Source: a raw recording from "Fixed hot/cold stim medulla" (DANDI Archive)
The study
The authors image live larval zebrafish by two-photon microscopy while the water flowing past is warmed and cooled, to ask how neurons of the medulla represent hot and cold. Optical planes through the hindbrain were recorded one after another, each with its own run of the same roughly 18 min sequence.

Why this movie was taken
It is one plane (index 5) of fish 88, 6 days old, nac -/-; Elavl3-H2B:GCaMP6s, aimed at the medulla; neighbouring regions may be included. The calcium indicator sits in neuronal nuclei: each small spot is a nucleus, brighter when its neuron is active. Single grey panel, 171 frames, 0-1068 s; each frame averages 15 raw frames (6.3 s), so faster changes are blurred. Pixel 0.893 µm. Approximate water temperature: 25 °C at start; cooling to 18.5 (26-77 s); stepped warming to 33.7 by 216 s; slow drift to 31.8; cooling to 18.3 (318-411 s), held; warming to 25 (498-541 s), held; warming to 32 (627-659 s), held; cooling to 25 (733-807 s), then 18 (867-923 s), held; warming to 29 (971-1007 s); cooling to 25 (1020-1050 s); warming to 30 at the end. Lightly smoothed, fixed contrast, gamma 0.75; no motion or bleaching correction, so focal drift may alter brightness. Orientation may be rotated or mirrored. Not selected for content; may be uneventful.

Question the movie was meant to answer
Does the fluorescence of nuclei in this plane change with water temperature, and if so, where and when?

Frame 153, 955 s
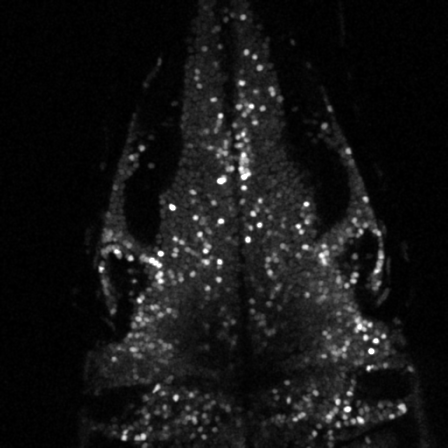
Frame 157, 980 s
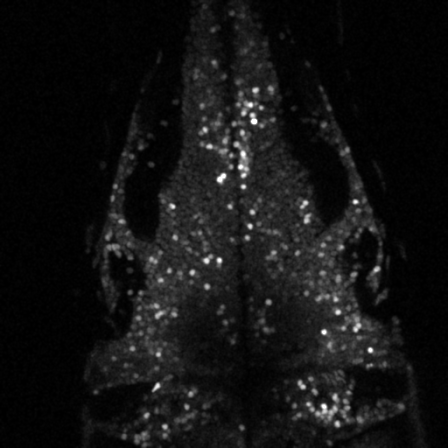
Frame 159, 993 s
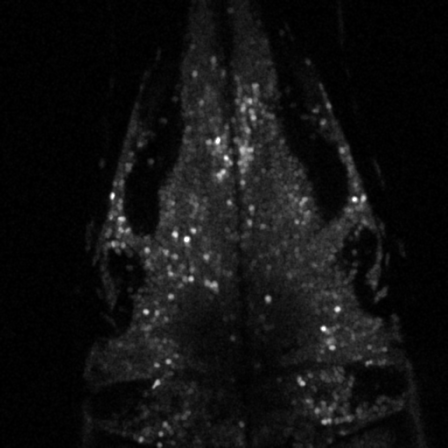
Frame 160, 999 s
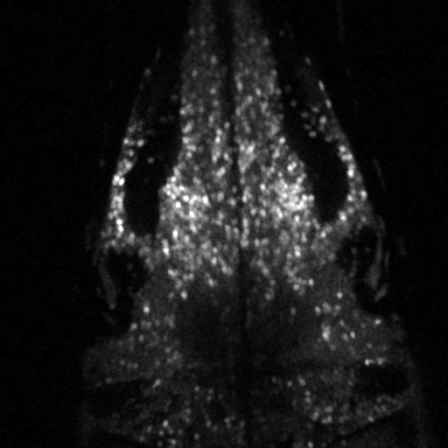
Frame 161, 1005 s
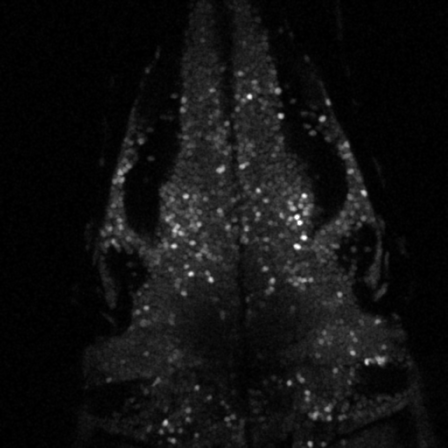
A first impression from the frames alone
Medulla-wide burst at 999 s during the fastest warming out of the cold. Most of the medulla brightens within one frame and collapses in the next, with the heat-active margins gaining most and the rostral tissue hardly changing. Caudal nuclei already look smeared at 993 s, so movement may have begun before the calcium peak. From the listed temperatures, 971-1007 s is the fastest large warming in the sequence, and it starts from about 18 °C. A thermally triggered escape or struggle is the leading guess, and a seizure-like synchronous discharge is less likely. The summary mentions a comparable burst at the same point in another larva, which would argue against a chance swim.

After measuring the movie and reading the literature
Hindbrain-wide flash in nerve cells during rapid warming
For about six seconds while the water warmed quickly, nerve cells across most of this fish's hindbrain brightened together, probably because the fish swam or struggled; similar flashes occur in other recordings when the water temperature is steady, so warming is not shown to be the cause.

What is missing comes first. There is no tail recording, static marker or raw frame series, so movement, its order relative to the calcium rise and its trigger are untested. The one test of the warming trigger that leaves out the discovery movie is not significant: 2 of 5 movies burst on the ramp, 0.64 expected, p=0.12.

The flash itself is real. In frame 160 (999 s) the medulla gains 119% and is nearly back one frame later. Of 162 bright sites there, 96 exceed 1.5 times their brighter neighbour in time, against none in a quiet frame. The lateral margins gain about fourfold, the middle 2.3-2.5-fold, the cord 1.4-fold, and tissue rostral of the gap nothing (0.98x). Background stays at 1.02x.

Movement probably accompanies it: nuclei are stretched along the body axis, more than in any other frame. Smear one frame earlier is slight and coincides with drift seen on other ramps too, so "movement first" is not shown. In-plane smear cannot add light, and the margins reach 2.4-2.5 times their maximum in any other frame. An equally smeared frame in fish 91 gains only 27%. A brief focal jump is disfavoured but not excluded.

Medullary bursts occur in 4 of 6 movies, from three fish. Three movies (fish 88 twice, fish 91) burst on this ramp; three do not, including fish 71. Two of the largest bursts, in fish 91 and fish 71, begin at steady 24-25 C. In fish 91 the steady-temperature and ramp bursts share a spatial pattern (rho 0.66; 0.62 after baseline correction), while neither resembles its heat-hold map (-0.22 and 0.07). That points to one recurrent motor-like state and away from a heat map, in that fish. Against this tidy picture, the smeared non-burst frame also correlates 0.30, the main flash resembles the heat-onset frame (0.39), and rostral tissue rises in some other bursts.

Including the main movie, the ramp coincidence is 3 of 6 with 0.78 expected, p=0.03 (0.015-0.08 by threshold), but chosen after the fact. Transients overall are not enriched in warming: 5 of 19, 4.3 expected.

My reading is a swim or struggle with wide medullary drive. Whether fast warming (0.36 C/s) helped it is open. Averaging 15 raw frames explains the one-frame width and the mixing of motion with calcium, but not a regional gain. The nearest opened paper, PMC12393609, already ties hindbrain activity to tail movement in larvae with this indicator. What remains new is one more instance, in a temperature run. The record does not mention it and no source paper was found. Tail video over repeated ramps would decide.

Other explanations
1. Motion or focus artefact for most of the gain (about 12%): for, frame 160 is the most smeared frame and the tissue drifts; a focal jump cannot be fully excluded without a static marker. Against, in-plane smear redistributes but does not add light; margins reach 2.4-2.5x their maximum in any of the other 170 frames; equally smeared fish 91 frame 36 gains 27% with 14% of 206 sites above 1.5x, against 48% and 33% in its bursts; fish 71 bursts with elongation only 0.03-0.08. But fish 91 frame 36 still correlates 0.30 with its ramp burst, so some shared motion or movement-related signal is present.
2. Sensory heat response (about 8%): for, heat-active margins gain most and the map resembles the heat-onset frame 108 (rho 0.39); against, weak heat-hold correlation and the steady-temperature bursts.
3. Seizure-like discharge (about 3%): against, one to three frames, no periodic recurrence and rostral tissue flat here; PTZ seizures generalise.
4. On timing: a chance swim unrelated to temperature (about 50%). Flow or valve disturbance (about 10%) is untestable here.

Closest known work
Nearest: PMC12393609 (opened in passages): head-fixed, tail-free larvae, same Elavl3-H2B-GCaMP6s, two-photon; struggles classified and tail-movement-associated activity found mainly in the hindbrain. What is left as new: only the occurrence of such bursts in a water-temperature run, with no tail record and no shown trigger.
PMC6134141 (passages): hindbrain calcium with tail tracking in restrained larvae; visual stimulus, struggles excluded.
PMC10545542 (passages): medullary V2a cells recruited in locomotion; stimulation can evoke struggles; labelled subset, electrical stimulus.
PMC7618495 (passages): reticulospinal modules over swim types; labelled cells, no heat.
PMC6424556 (passages): PTZ seizures involving all brain regions.
PMC5025543 (passages): heat and cold as aversive stimuli, behaviour only.

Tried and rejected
Lamp or gain change: rejected (background 1.02x, rostral 0.98x). Saturation: rejected. Smear alone: disfavoured, not excluded. Seizure: no generalisation or recurrence seen.
The first event threshold caught slow cold plateaus; the transient filter still keeps some cold peaks at 63-75 and 409-415 s, which dilutes the general warming test.
Averaging: each frame is a mean of 15 raw frames, so a swim of under 6 s becomes one frame, movement and calcium are mixed, and stretched nuclei can be a sum of shifted positions. Averaging cannot create the regional rise in mean brightness. The fixed contrast and gamma were undone only approximately; clipping would understate the peak. No excerpting: the whole run bar 11 raw frames is shown.
Rostral sparing is not universal: rostral ROI rises +24-25% in fish 88 plane 8 (534-541 s), +14-17% in fish 91 (132-138 s) and +47% in plane 12 (597 s).
Movement before calcium: not resolvable.

